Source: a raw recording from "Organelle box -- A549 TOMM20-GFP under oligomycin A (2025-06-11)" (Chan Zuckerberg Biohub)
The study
Uninfected live A549 human lung adenocarcinoma cells, GFP-tagged at the endogenous TOMM20, were given oligomycin A (0.5 or 5 uM), which blocks mitochondrial ATP synthase, or the vehicle DMSO. Imaging began 3 h or 21 h after addition, with nine fields per condition, one well each.

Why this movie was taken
It is one field of well 06 (5 uM, added 3 h before the first frame), part of a collection pairing an organelle reporter with brightfield and a nuclear stain across doses and times. It was not chosen for what it shows and may be uneventful. Top left: TOMM20-GFP (mitochondrial outer membrane). Top right: brightfield, one plane. Bottom left: nuclear stain. Bottom right: merge, GFP green, nuclei magenta. Spinning-disk confocal, 0.349 µm per pixel. Only 3 frames, at 3, 4 and 5 h after treatment, so cells can move, divide or detach unseen between them. GFP is a maximum projection that may not span the whole cell depth. Contrast is fixed (gamma 0.7) and the brightest parts can saturate; bleaching, drift and focus are uncorrected. There is no pre-treatment frame; DMSO fields are separate movies.

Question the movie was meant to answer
Do the mitochondrial marker, the nuclei or the cells' outlines change between 3 and 5 h after 5 uM oligomycin A, and if so, how?

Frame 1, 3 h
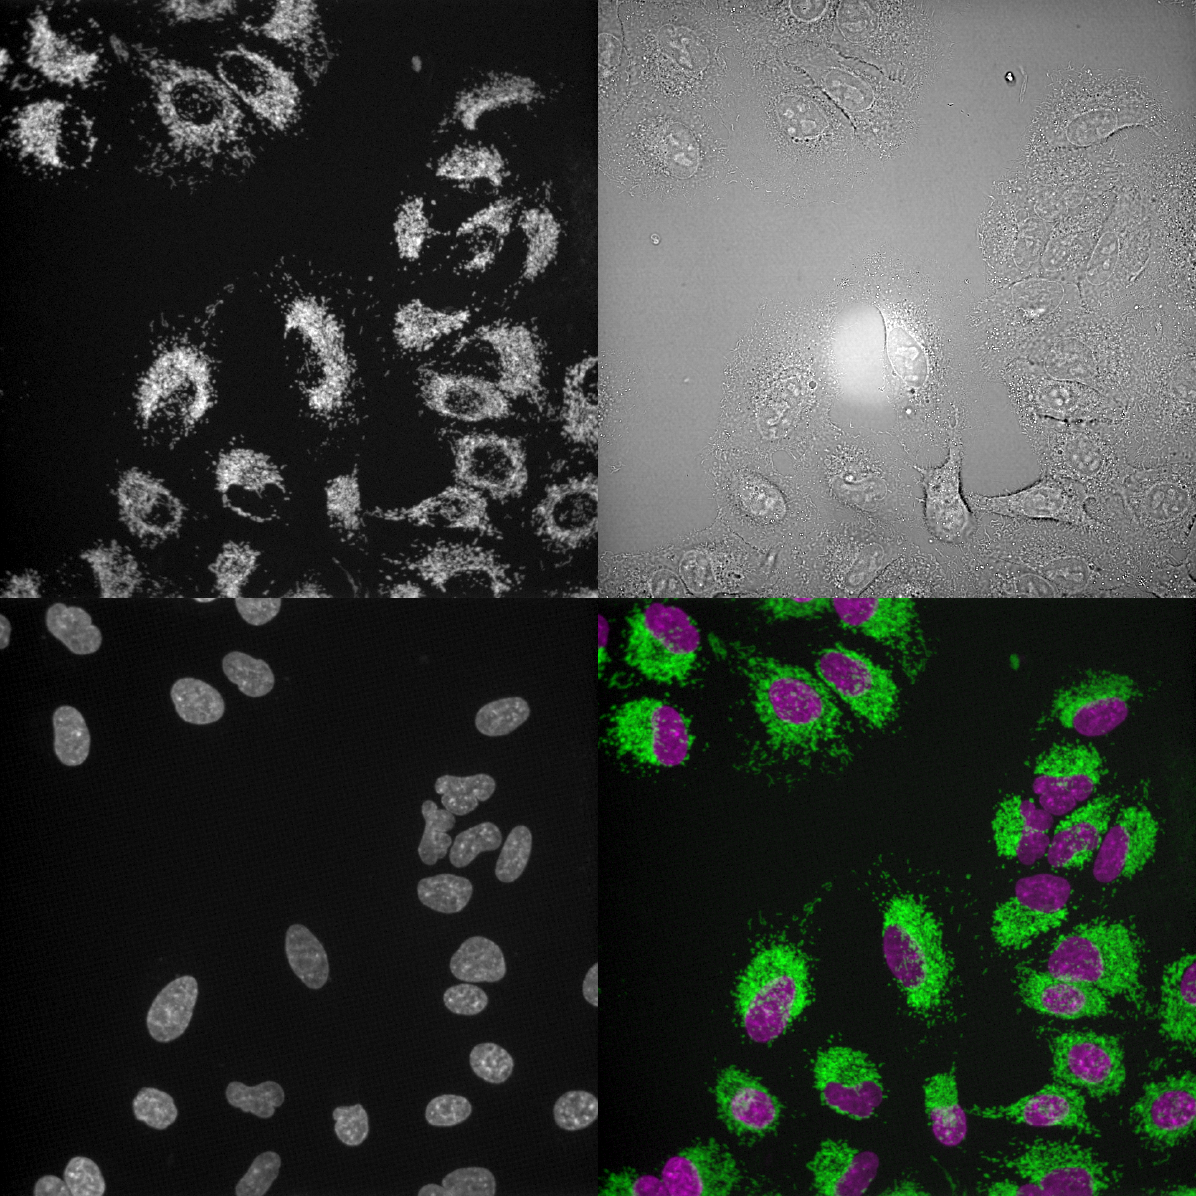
These A549 cells carry GFP on TOMM20, an outer-membrane receptor that helps bring nuclear-encoded proteins into mitochondria. The tag therefore reports where mitochondria are and what shape they take, not their membrane potential or ATP output. Normally, respiration pumps protons across the inner membrane and ATP synthase uses their return to make ATP, while fusion, fission and microtubule transport shape the network. Oligomycin blocks that proton return: in other work, respiration slows, membrane potential tends to rise and cells rely more on glycolysis, which A549 cells can usually do when glucose is available. The test is whether mitochondria, nuclei or cell outlines change under this block.

Three hours in, the cells are alive-looking and attached: they lie thin and spread, with visible nucleoli and no evident rounding or blebbing. All clearly visible nuclei look interphase, with no condensed mitotic or pyknotic chromatin, though several are lobed or indented. The mitochondria, however, are already short. They crowd around the nucleus, often as a cap on one side, and thin out into dots, short rods and a few curved tubules toward the periphery. Cells given vehicle for the same 3 h have longer, branching tubules, as do cells given a tenth of this dose, so the fragmented state is probably not just an A549 baseline. Fission outpacing fusion under the block could produce it. With no pre-treatment frame and one well per condition, a difference between wells remains possible, and overlap in the projection hides connections within the dense caps.

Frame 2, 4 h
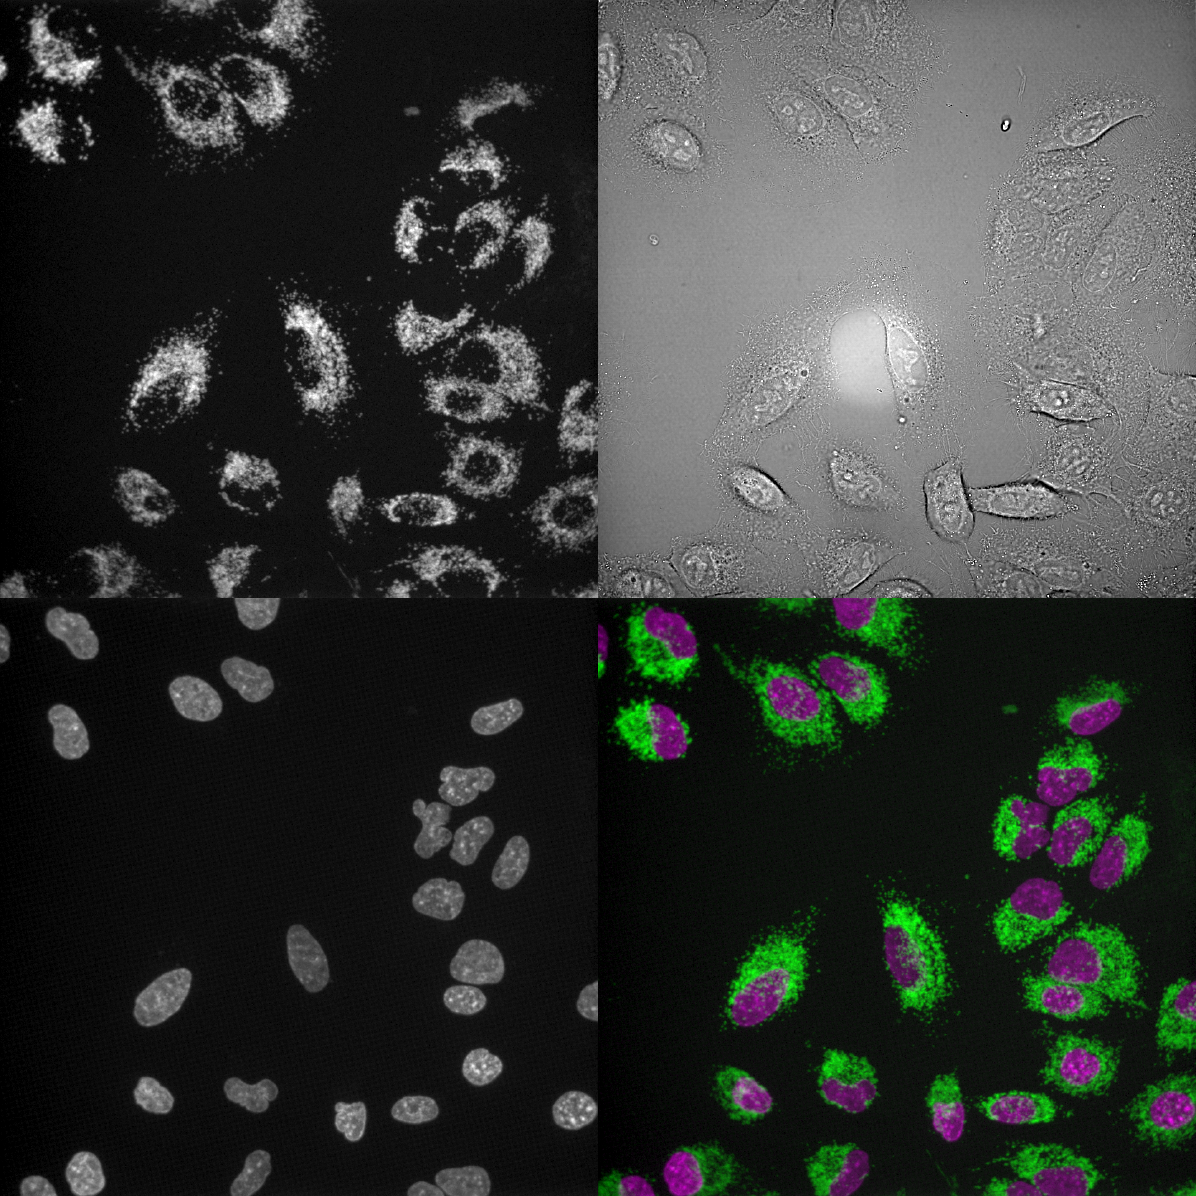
The cells begin to pull in, and their mitochondria retreat toward the nucleus while shortening slightly. The share of TOMM20-positive area lying more than 8 µm from a nucleus falls from about 25% to 17%; rods and curved tubules at the margins give way to dots, and the beaded thread around one lower cell's lobed nucleus is now shorter and interrupted. Vehicle-treated cells also retract and shorten their mitochondria over the same hour, so these changes cannot be credited to oligomycin alone; repeated illumination or handling could contribute. In other work energy stress can favour division through AMPK and the fission GTPase DRP1. Loss of fusion through OPA1 cleavage is less certain: in RPE1 cells oligomycin caused it when they depended on respiration, not when they were glycolytic (PMC4021475). Tubules can also round up without dividing, and a focus shift could exaggerate the dots. The dimmer TOMM20 signal need not mean protein loss, since vehicle cells dim at least as much.

Contraction is clearest in the lower group. One cell withdraws its long process and becomes a compact spindle, its mitochondria drawn into a ring around the nucleus; its neighbour also loses a process, and about four others gain sharper, tighter edges. Remodelling of actin and adhesions is probable, whether from energy stress, ordinary motility or light exposure. Most cells stay spread. Their nuclei are little changed, though those of some contracting cells look about a fifth smaller, and none shows mitosis or pyknosis.

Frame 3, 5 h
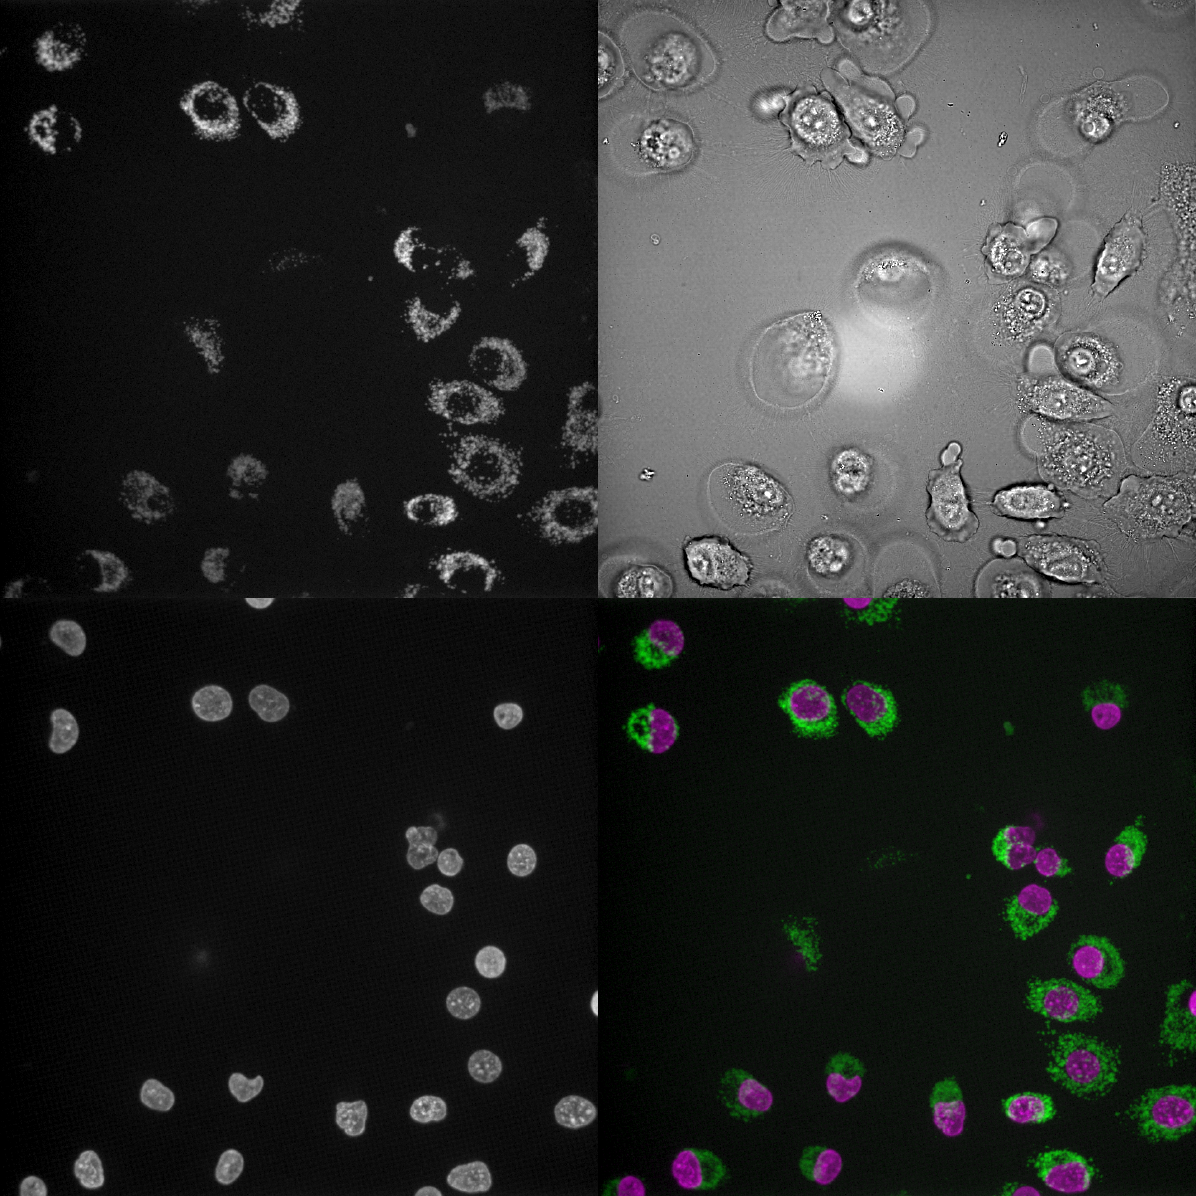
Many cells are now injured or dying, in a pattern closest to oncotic (swelling) necrosis. Large, clear membrane balloons rise from most cells while granular cytoplasm and mitochondria draw in around the nucleus, and fine retraction fibres mark where spread edges had been attached. ATP shortage could cause this: ion pumps fail, water enters, and membrane detaches from the actin cortex. The balloons recur elsewhere in this well, whereas vehicle cells at the same time contract and form at most small, mostly spiky blebs. Ballooning is therefore the part most likely tied to the drug, while the contraction is shared. ATP loss alone is not a sufficient explanation: cells given the same dose 21 h before imaging show no such balloons. A combination of acute block and stress from imaging is a plausible guess.

Many nuclei shrink and round up, losing roughly a third to a half of their projected area. Vehicle nuclei shrink too, but less, and their stain brightens much more, so brighter stain here is not good evidence of chromatin compaction; dye uptake and rounding could explain it. None shows clear apoptotic fragmentation, but apoptosis is not excluded. The two isolated central cells become pale balloons with little TOMM20 and almost no nuclear stain. A blurred nuclear remnant in one suggests lifting out of focus, though nuclear breakdown is possible.

TOMM20 dims unevenly between cells, from about a fifth to four fifths of the 3 h signal remaining, so uniform bleaching cannot explain it all. Vehicle cells dim about as much on average, so the dimming does not show protein loss. Several cells to the lower right keep dispersed mitochondria, so severity or timing varies.

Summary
A549 cells make ATP by glycolysis and by mitochondrial ATP synthase, which oligomycin blocks. ATP powers the ion pumps that hold cell volume and the actin cortex that supports the membrane. TOMM20-GFP shows mitochondrial position and shape, not energy output. At 3 h the cells were attached and spread, with interphase nuclei, but their mitochondria were already short rods and dots around the nucleus, where vehicle cells had longer tubules. At 4 h mitochondria had retreated further from the margins, and several cells had contracted or tightened while most stayed spread. By 5 h most cells carried large clear balloons or smaller blebs, their granular cytoplasm and mitochondria had drawn inward, and many nuclei were smaller and rounder. This resembles oncotic injury, probably from failed volume control and membrane detachment from the cortex, although neither ATP nor membrane permeability was measured. Some cells toward the lower right kept dispersed mitochondria. The severe change developed within a single unseen hour.

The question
Yes, all three change. Mitochondria are already short at 3 h, retreat and become slightly more punctate by 4 h, then retract strongly and dim unevenly by 5 h. Nuclei change little from 3 to 4 h, then many round up and lose roughly a third to a half of their projected area by 5 h. Outlines tighten in several cells at 4 h and balloon or bleb in most at 5 h. A matched vehicle field separates these only partly. Vehicle cells also contract, draw in and shorten their mitochondria, dim to a similar degree and shrink their nuclei, though less, so the 3-to-5 h trend is partly shared, perhaps through illumination or handling. What vehicle cells lack is the short-mitochondria state at 3 h and the large balloons at 5 h. Both recur in a second field of this well and are the best candidates for a drug effect, but with one well per condition and no unimaged wells the attribution stays provisional.

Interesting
1. Contraction and ballooning look like separate steps. Of the lower cells compact at 4 h, one balloons by 5 h while the spindle that lost its process stays compact, and vehicle cells contract without ballooning. Contraction may be a general stress response, with ballooning needing the drug as well. Confidence is moderate, from few cells and wells. Imaging every minute with an actin reporter and a death dye would test it.

2. Nuclei shrink in outline while cell membranes balloon. ATP loss compacts chromatin in other cells, but in ischaemic heart-derived cells it did so without a significant change in nuclear volume (PMC4635527), and nuclei may simply round up as cytoskeletal tension falls. Shrinkage and stronger stain in vehicle cells favour at least some of this simpler cause. Three-dimensional nuclear volume and a chromatin-compaction reporter would separate these.

3. Many cells fail within the same hour, yet a field given the same dose 21 h before imaging shows no balloons by its last frame. This argues against exhausted ATP as the whole cause and suggests a shared trigger acting on recently blocked cells, such as light, glucose depletion or a change in the well. The near-synchrony is clear; the trigger is a guess. An ATP sensor, glucose supplementation, and unilluminated treated wells would discriminate.

